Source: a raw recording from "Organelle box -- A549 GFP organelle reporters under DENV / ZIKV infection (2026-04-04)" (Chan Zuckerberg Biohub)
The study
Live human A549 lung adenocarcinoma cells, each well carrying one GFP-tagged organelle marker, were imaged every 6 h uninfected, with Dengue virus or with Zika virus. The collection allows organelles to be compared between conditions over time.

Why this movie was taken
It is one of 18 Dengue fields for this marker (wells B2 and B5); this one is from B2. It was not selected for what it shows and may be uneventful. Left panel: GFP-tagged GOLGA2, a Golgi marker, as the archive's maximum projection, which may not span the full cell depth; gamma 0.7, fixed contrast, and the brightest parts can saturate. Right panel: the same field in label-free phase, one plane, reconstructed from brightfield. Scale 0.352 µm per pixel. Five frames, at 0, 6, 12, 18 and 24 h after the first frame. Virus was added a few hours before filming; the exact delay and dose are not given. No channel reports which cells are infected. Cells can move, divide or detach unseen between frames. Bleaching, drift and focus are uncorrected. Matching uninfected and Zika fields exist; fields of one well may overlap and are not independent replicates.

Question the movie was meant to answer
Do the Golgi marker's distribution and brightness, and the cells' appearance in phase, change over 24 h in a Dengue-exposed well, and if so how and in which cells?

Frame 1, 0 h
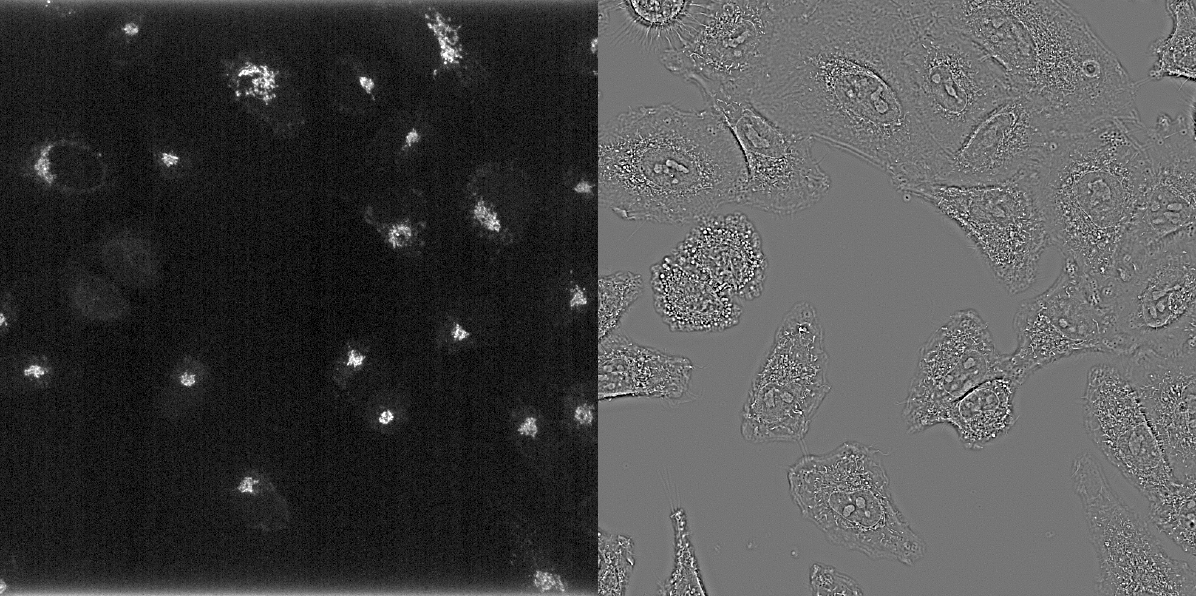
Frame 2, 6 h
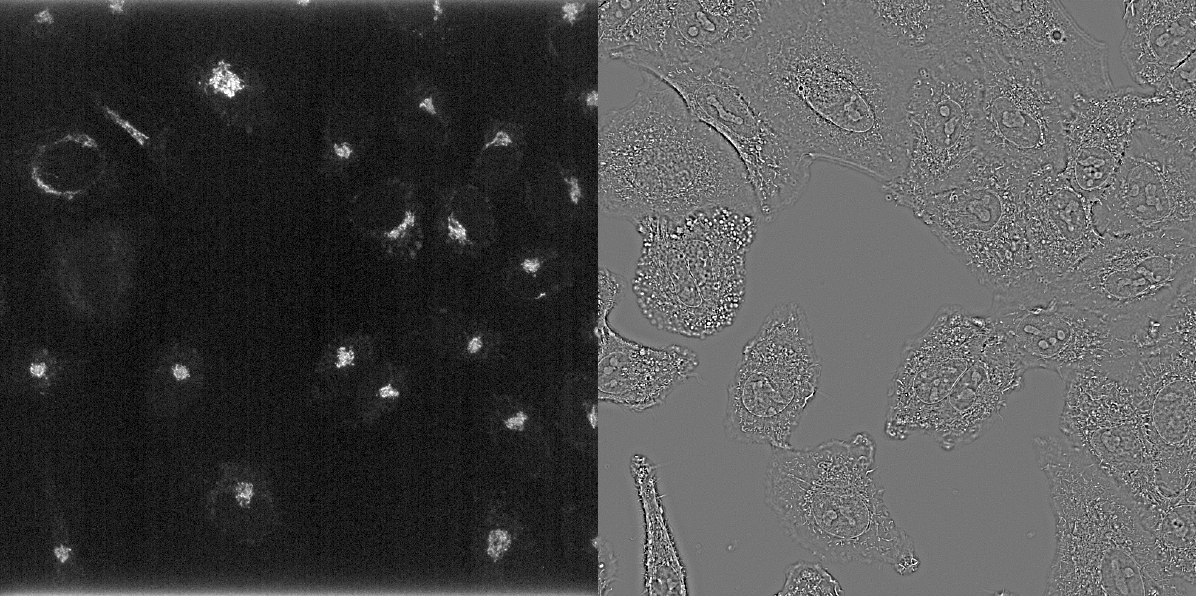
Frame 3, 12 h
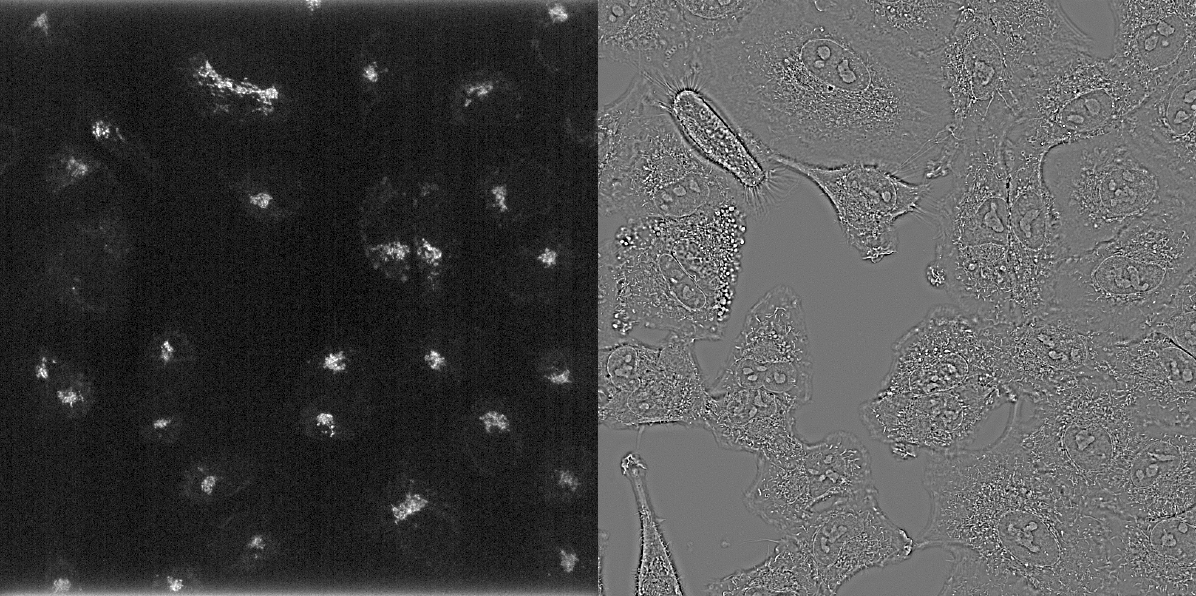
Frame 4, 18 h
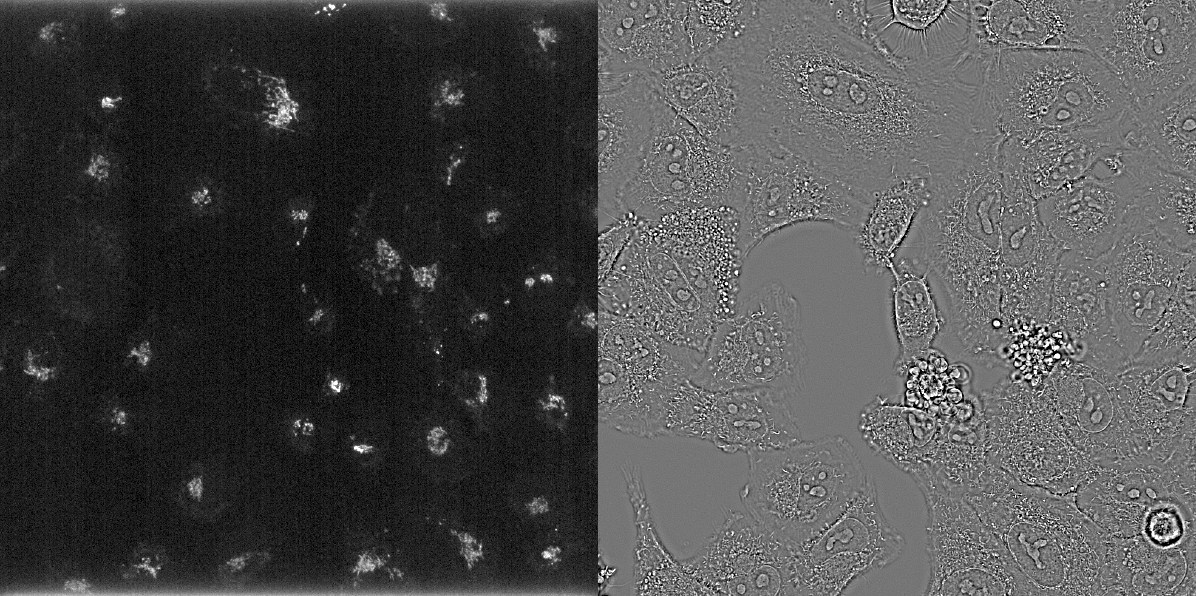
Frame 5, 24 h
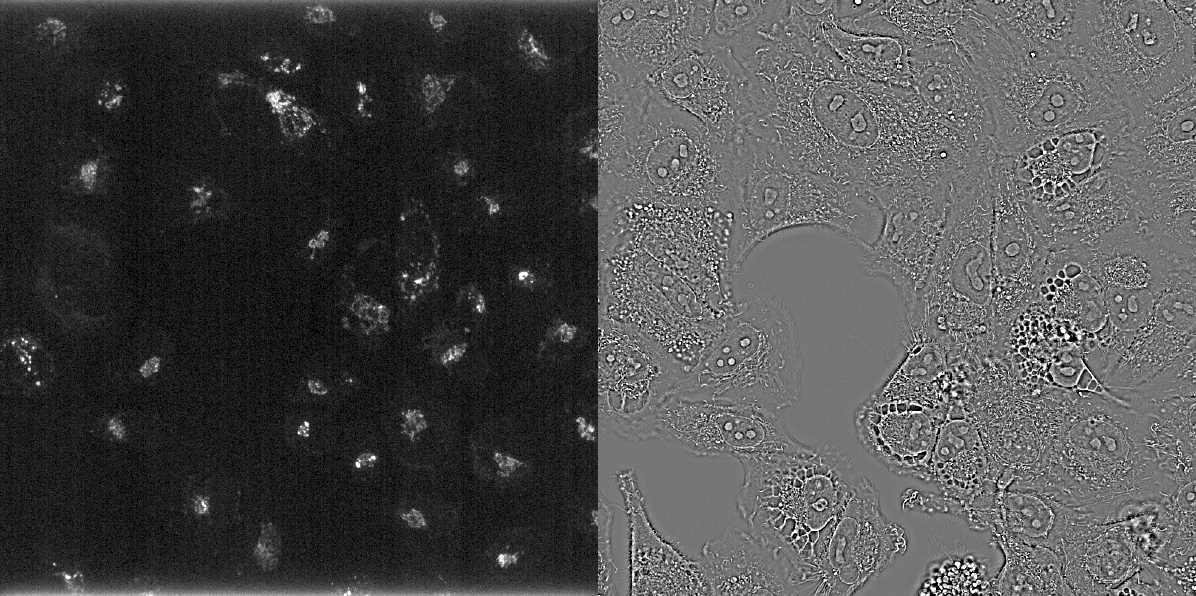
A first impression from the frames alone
Cells that looked ordinary at 18 h fill with clear vacuoles by 24 h while the cis-Golgi stays gathered in a vacuole-free zone. Seen: within one interval, cells with smooth cytoplasm and clear nucleoli become packed with large clear vacuoles. These form rings or a beaded row along the cell margin and leave a granular zone around the nucleus, where GOLGA2 usually stays compact. No obvious GOLGA2 rim surrounds the vacuoles. The earlier comparison found vacuolated cells in all three dengue fields and in none of three uninfected fields. Known from other work: Zika can swell the ER before paraptosis-like death. Inference: the marginal row would also suit fused macropinosomes or endolysosomes, so an ER origin should not be assumed. The fast, patchy onset suggests each cell crosses a threshold rather than accumulating vacuoles slowly.

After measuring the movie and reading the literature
Some dengue-exposed cells fill with clear vacuoles
By 24 hours of filming, 17 cells in three dengue-exposed fields were packed with clear bubbles, a look not found in the two uninfected fields or the one Zika field opened, while the Golgi stayed gathered beside the nucleus in the 12 vacuolated cells where it was checked.

What cannot be tested comes first: no channel marks infection, no ER, endosome or fluid marker is present, and frames are six hours apart. Cause, origin and threshold are therefore inferences.

What is seen is clear. At 24 h, 6 cells in the main dengue field, 6 in a sister field and 5 in a second dengue well are packed with clear, close-set vacuoles around the margin or on one side, sparing a granular patch by the nucleus. That is 17 cells, about 11 % by a rough Golgi count. I found none in two uninfected fields or one Zika field. With fields as the unit this is suggestive, not statistical proof. A detector gave 33, 62 and 33 clustered compartments in dengue, 0 and 2 in uninfected and 6 in Zika. The lowest dengue field stayed above the highest other field at six settings, once narrowly (35 v 26).

Onset is fast in the two cells that can be traced firmly by nuclear shape; both lacked vacuoles at 18 h. Most others are matched by position only. Against strict onset, two main-field cells had small clearings at 18 h, and one uninfected cell gained isolated round vacuoles.

The Golgi lay in the vacuole-free zone in 12 of 12 definite cells of the B2 fields. Thirteen vacuolated cells, one marginal, did not differ detectably from 42 neighbours in Golgi area, spread, fragments or signal. GFP around vacuoles showed no strong rim: medians were near zero, though means leaned positive, and an injected two-unit rim was recovered. A strong cis-Golgi coat is unlikely; a faint one is not excluded.

Could processing have made it? Phase is a single plane, so projection cannot create the vacuoles; reconstruction may sharpen their rims but would not select these cells. GFP is a maximum projection, so Golgi position is known only in the image plane, and saturation could hide brightness differences. Five frames could hide intermediate stages.

I favour a dengue-linked cytopathic effect (about 0.8), with ER swelling the leading origin (about 0.5) by analogy with Zika. Fluid-filled endosomes and a bystander effect remain open; several vacuolated cells adjoin dying ones.

The nearest opened paper is PMC10476378, with vacuolised dengue-infected glioma cells by electron microscopy. What is left as new is modest: live timing and no detected Golgi change in A549. The record has no paper. The archive's NCLN and LAMP1 lines would decide the origin.

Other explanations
1. Macropinosome fusion or endolysosomal swelling, about 0.35 as the origin. For: clear peripheral rows. Against: nothing decisive. Needs fluid tracer or LAMP1; cannot be run here.
2. Bystander effect of dying neighbours or soluble factors, about 0.2. For: several vacuolated cells in DENV_8 and DENV_2 lie where or beside where blebbing cells were at 18 h; dengue-exposed monocytes vacuolate with TNF. Against: others stand apart, and the Zika field has blebbing cells without honeycomb neighbours. Needs an infection marker.
3. Culture ageing, imaging stress or inoculum composition, about 0.15. For: one uninfected cell gains round vacuoles. Against: no honeycomb in 0/2 uninfected and 0/1 Zika fields. Needs a mock-inoculum well; none described.
4. Focus or reconstruction artefact, under 0.03. Against: sharp neighbours in the same plane, closed septa, three fields.
5. Lipid droplets, under 0.05. Against: dark clear contrast, opposite to the bright granules of other cells; inference from contrast.
6. Golgi-derived, about 0.05. Against: no detected strong rim and unchanged Golgi size. Not excluded: faint coat, or trans-Golgi membrane without GOLGA2.

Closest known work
Nearest opened: PMC10476378 (passages): dengue 3 in adherent human U251 glioma cells, vacuolised cells and hypertrophic ER by electron microscopy with one isolate. Same: vacuolation with dengue. Differs: cell line, fixed, no onset timing or Golgi measure, read as apoptosis.
PMC8121593 (opened, passages): dengue-exposed whole blood, vacuolated monocytes at 24 h, TNF-linked. Differs: cell type, fixed smears.
PMC7508361 (opened, passages): Zika in human myoblasts, paraptosis-like vacuolation.
PMC6971992 (opened, passages): review of Zika and the ER, describing ER-derived vacuoles.
PMC9555206 (opened, passages): Zika vacuoles in human neural progenitors.
PMC5470047 (Zika massive vacuolization and paraptosis-like death): tried, not in the open collection; known only through citing papers. Whether it tested dengue is unchecked.
PMC4329815 (not opened; abstract): macropinocytic vacuolation, for the rival.
Left as new: live timing within 6 h for two cells, and no detected Golgi change in vacuolated dengue-exposed A549 cells.

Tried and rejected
Golgi compaction or fragmentation in vacuolated cells: no difference detected. Strong GOLGA2 vacuole rim: not detected; the injected rim was recovered, but small positive means remain. Duplicate frames or focus as cause: rejected. Detector counts as true vacuole numbers: rejected, misses and false hits. Strict all-or-none onset: weakened. Controls entirely vacuole-free: rejected, one cell with round vacuoles. Two of the 19 further candidates dropped as debris or unclear and one as marginal in the recount.

